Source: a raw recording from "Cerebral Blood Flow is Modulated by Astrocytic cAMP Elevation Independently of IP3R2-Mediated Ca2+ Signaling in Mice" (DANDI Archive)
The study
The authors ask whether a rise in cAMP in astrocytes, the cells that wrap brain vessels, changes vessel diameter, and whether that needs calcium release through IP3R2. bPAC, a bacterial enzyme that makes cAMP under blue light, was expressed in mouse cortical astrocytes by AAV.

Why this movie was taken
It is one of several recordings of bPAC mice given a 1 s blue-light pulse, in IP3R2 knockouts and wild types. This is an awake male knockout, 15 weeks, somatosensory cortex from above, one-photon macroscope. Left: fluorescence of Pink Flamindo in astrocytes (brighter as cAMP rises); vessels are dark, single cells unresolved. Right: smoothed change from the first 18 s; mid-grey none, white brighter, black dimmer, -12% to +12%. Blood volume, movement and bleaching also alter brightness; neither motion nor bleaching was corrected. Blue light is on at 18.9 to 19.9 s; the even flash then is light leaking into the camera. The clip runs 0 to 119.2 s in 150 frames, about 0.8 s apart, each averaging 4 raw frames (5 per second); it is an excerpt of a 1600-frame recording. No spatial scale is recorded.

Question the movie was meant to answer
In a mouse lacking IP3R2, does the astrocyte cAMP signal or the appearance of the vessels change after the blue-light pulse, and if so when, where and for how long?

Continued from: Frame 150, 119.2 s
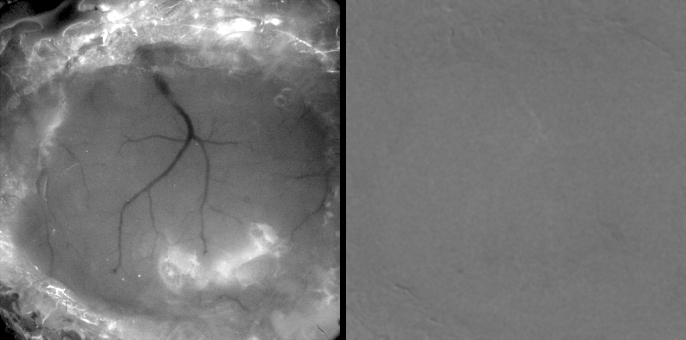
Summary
Cortical astrocytes sheathe brain vessels, and bPAC lets blue light make cAMP in them directly, without IP3R2. Pink Flamindo reports that cAMP, but haemoglobin and movement also change its brightness. Before the pulse, cortex and vessels were steady except for a brief vessel brightening from 6.4 to 8.8 s. At 19.2 s, leaked light hid any early response. From 20.8 s the cortex stayed brighter than bone, most strongly around the bright tissue patch. This excess was level from about 23 to 30 s, halved by about 46 s and was nearly gone by 60 s, as expected if bPAC shut off and phosphodiesterases cleared cAMP. The vessels followed another course: they brightened at 20.0 to 21.6 s and 28.8 to 33.6 s, were slightly dark at 35.2 s, and brightened again around 53, 76, 81.6 and 103 s. Less blood in the vessels, probably driven by body movement, explains these swings better than defocus, because they paled without widening. The trunk before its branch point also changed width slowly: about 5% narrower until 32 s, up to 14% wider near 59 s, and narrower again after 101 s. By 119.2 s cortex and bone were both slightly below baseline, probably through bleaching.

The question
Partly answered. After the pulse, the Pink Flamindo signal rose across the cortex for about 40 s (20.8, 35.2, 44.0 and 49.6 s), which fits a cAMP rise without IP3R2. A second recording of this mouse gives the same time course, so the rise follows the pulse. The leak hides its onset and blood loss could contribute. Photoactivation is less likely: Pink Flamindo alone hardly responded to blue light (PMC5544736). The vessels also changed: they paled within 2 s of the pulse, and one trunk segment narrowed and later widened (20.8, 49.6, 59.2 s). However, a similar event at 6.4 s preceded any light, the segment narrowed as much near 103 s without it, and the second recording shows neither lasting narrowing nor slow widening. A vessel response caused by cAMP is therefore neither shown nor excluded. A bPAC-free control, repeated pulses and higher-resolution diameter measurements are needed.

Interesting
1. Separate surface vessels pale together for a few seconds, before the pulse (6.4 s) and repeatedly after it (52.8, 81.6, 103.2 s). In these four, the brain also slips slightly relative to the bone, so body movement may be pushing blood out of the vessels. I am confident they recur and lose darkness, less so of the cause. Filming behaviour while tracking haemoglobin absorption would test this.

2. The cAMP-like rise is strongest around the bright tissue patch, at about 5% above bone, and smaller in its core, at about 3% (20.8 to 49.6 s). Astrocytes there may express more bPAC or sensor, or be reactive, while fluorescence unrelated to cAMP dilutes the core. The pattern is clear, its cause a guess. Histology for bPAC, sensor and GFAP, plus a map of light intensity, would help.

3. One trunk segment darkens and widens by about a tenth for over 20 s (about 43 to 64 s, widest near 59 s), interrupted by the event at 52.8 s, while its neighbours keep their width. Its two edges move apart, so this is a real local widening, perhaps spontaneous tone in an arterial wall or a rebound as cAMP falls. I am confident of the widening, not of its link to cAMP. Repeated pulses with two-photon imaging of a dye-filled vessel, to tell artery from vein, would separate these.

